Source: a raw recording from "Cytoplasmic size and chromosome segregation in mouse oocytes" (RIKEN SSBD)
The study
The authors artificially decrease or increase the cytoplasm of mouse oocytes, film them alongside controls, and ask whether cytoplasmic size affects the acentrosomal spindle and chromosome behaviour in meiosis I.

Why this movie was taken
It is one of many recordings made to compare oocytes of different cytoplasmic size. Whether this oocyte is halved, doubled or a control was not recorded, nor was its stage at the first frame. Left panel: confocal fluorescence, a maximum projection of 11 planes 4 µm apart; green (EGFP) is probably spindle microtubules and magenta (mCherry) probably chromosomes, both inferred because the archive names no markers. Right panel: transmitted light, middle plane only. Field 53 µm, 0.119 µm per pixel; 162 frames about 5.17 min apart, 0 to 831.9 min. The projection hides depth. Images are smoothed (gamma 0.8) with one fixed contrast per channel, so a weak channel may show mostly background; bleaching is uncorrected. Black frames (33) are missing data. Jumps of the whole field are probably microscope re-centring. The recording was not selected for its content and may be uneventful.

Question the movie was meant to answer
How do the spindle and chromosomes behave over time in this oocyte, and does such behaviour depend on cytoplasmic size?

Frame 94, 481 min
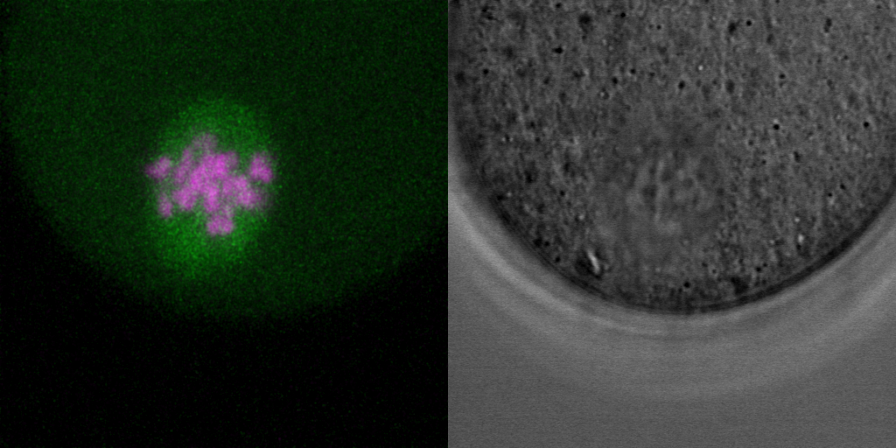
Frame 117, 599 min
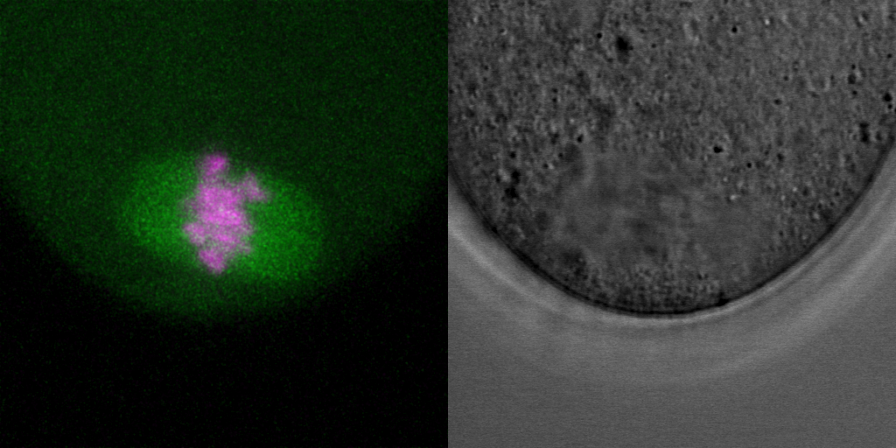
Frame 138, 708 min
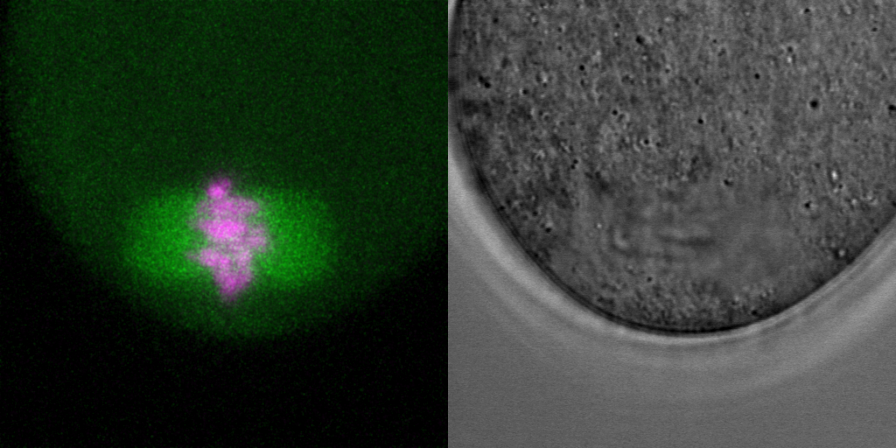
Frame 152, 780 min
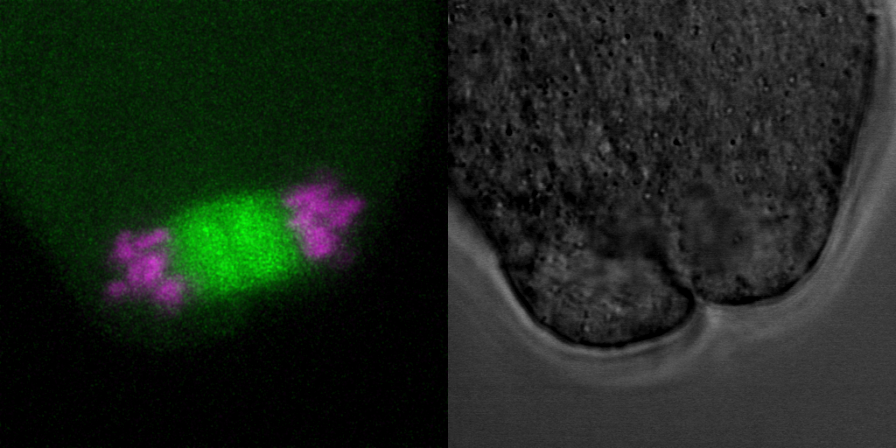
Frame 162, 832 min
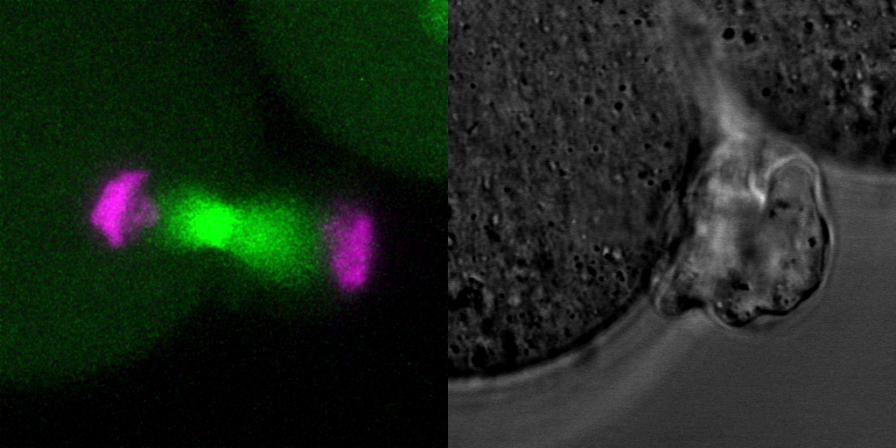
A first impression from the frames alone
The anaphase 'rotation' is mostly the oocyte body moving round a spindle that barely turns in the laboratory frame. Seen: from 780 to 806 min the line joining the two chromosome sets turns only about 25 degrees in the image (rising about 15 degrees, then falling about 10 degrees; by-eye estimates), yet its angle to the oocyte radius falls by about 75 degrees. The bulk of the oocyte lies above the spindle at 780 min and to the retained-set side at 806 min. Stage re-centring shifts the field but cannot rotate it. Inference: most of the reorientation is the cell body redistributing as one of two bulges flattens back, rather than a motor turning the spindle inside a fixed cell. Unequal contraction or softening of the two bulges could then choose the polar body and produce end-on geometry. Established: late movement after anaphase onset can restore asymmetry in mouse oocytes (cited in the notes), but this movie raises a mainly cortical route.

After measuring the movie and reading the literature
Dividing spindle ended end-on with little turning
In 2 of 3 mouse eggs seen dividing, the dividing spindle went from lying along the egg surface to pointing nearly straight out while its own direction in the flat image changed little (about 26 degrees in one, almost none in the other), whereas in the third it turned by 47 to 59 degrees; what moved it was not tested.

What could not be settled comes first. Granule matching, the test that would separate whole-oocyte rolling from flow, passed its synthetic control but failed on real pairs, quiet ones included. The main movie has no outside reference during the swing. There is no actin or myosin label and no depth information. So the mechanism is untested.

What is seen: when this oocyte enters anaphase the spindle lies along the cortex; a furrow cuts in from the near side, two bulges form at frames 151-153, and by 157 one is the polar body and the other has flattened. The chromosome axis turns about 26°, from +15.9° to -10.0°, while its angle to the oocyte radius falls from 87-90° to 9-20°. The rest, 42-57° depending on assumed radius, comes from the oocyte centre lying above the spindle first and to its left later. Fits at 152-153 are rough, and most of the swing falls in the gap at missing frame 154.

The reader's wording, that the body moves round the spindle, is weaker. The field is probably re-centred on chromosomes, so a travelling spindle would look parked. In L46, with a neighbour in view, the oocyte keeps its bearing to that neighbour (45-50°) while the spindle's position swings from about +40° to -25 to -30° and shifts about 31 µm, against 8-10 µm for the body (hand-picked edges, rough body fits, focus change at 127). The L46 axis is -35° at 125 and 130, but -39.6° and -15.9° between.

L19 goes the other way: the spindle bends and its axis turns 47° by frame 101 and 59° by 103, against about 36° for the radius by 101. L31 shows no anaphase in the frames viewed. The count is therefore 2 of 3 oocytes for relative geometry, 1 of 3 with an outside reference, and 1 of 3 against.

Could the data handling produce it? Maximum projection hides tilt, so the true axis turn may be larger; it also blends outlines from several planes. Re-centring shifts the field but cannot turn it. Missing frames hide the fastest step. None of these explains the change from along-surface to end-on, but tilt could make the axis look steadier than it was.

The shape sequence is known from meiosis II (PMC8448345; PMC3179692), and a parallel, then rotating, spindle in meiosis I has been proposed and disputed (PMC6168559). The source abstract does not mention it; the full paper could not be read. What is left as new is small: the split between axis turn and displacement, in three oocytes that do not agree.

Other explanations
1. The oocyte body redistributes round a stationary spindle (the reader's reading). For: in-image geometry. Against: presumed re-centring on chromosomes; in L46 the spindle moves more than the body relative to a neighbour. In the main movie the two readings cannot be told apart. About 0.15.
2. Ordinary active spindle rotation inside the cell, offset by whole-oocyte rolling (about +50° roll, -76° turn). Oocytes appear to lack a zona and touch neighbours; L19 shows that true turning occurs in this dataset. Granule matching recovered a synthetic 50° turn (score 0.78), but real pairs, quiet 5-min ones included, scored 0.23-0.33 with incoherent angles. Not excluded; about 0.25.
3. A turn in depth hidden by the projection. For: set separation grows 21 to 28 µm. Against: growth is gradual, and L46 and L19 reach similar projected lengths (26.7 and 31.7 µm), which does not measure tilt. About 0.1.
4. Pushing by the neighbouring oocyte. In the main movie it is seen only from 155, then keeps a near-constant offset from the spindle. Could add to the 155-156 step; not tested. About 0.05.

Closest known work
PMC8448345 (passages opened) is nearest: meiosis II; spindle parallel to the cortex, two protrusions, one-sided RhoA furrow, spontaneous symmetry breaking, rotation, collapse of the protrusion over the retained set. It also notes a proposal that opposed cytoplasmic flows rotate the spindle. Same sequence of shapes. Differs: meiosis II, and in the passages read no split between image-frame axis turn and motion round the oocyte.
PMC3179692 (passages opened): meiosis II; one-sided furrow plus cap protrusion rotate the spindle, then two-sided furrowing. No such split in the passages read.
PMC6168559 (passages opened): meiosis I; spindle-driven protrusion after anaphase onset. Cites conflicting views, including a parallel meiosis I spindle that turns 90° after anaphase. Differs: supports protrusion driven by spindle advance into the membrane.
PMC7341875 (passages opened): meiosis I; one-sided deep furrow and broad bulge after Nampt depletion, one-sided deep furrows also after Mos depletion. The passages read do not describe this geometry.
Left as new: only the split itself, in 3 oocytes, one of which goes the other way.

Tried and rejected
Granule matching with rotation search: positive control passed, but real frames are decorrelated within 5 min, so rolling and flow could not be separated. Outside reference in the main movie: neighbour seen only from 155, too late. Automated neighbour fits in L46 latched onto the wrong edge at 123 and 125 and a second script failed; replaced by hand-picked edges, where the R=27 µm neighbour fit at 125 failed (rms 46 px) and was discarded. Some L46 body fits were poor (frame 124 rms 17-22 px, 127 rms 21-24 px). L19 body fits at 103 and 110 are poor (rms 22-33 px); 101 (8-10 px) was used. Correction made on re-checking: the L46 body shift is 8-10 µm, not 'about 9', and the L19 turn is 47° at the frame where its radius could be fitted, 59° two frames later. No further test could be run: the call budget is spent.

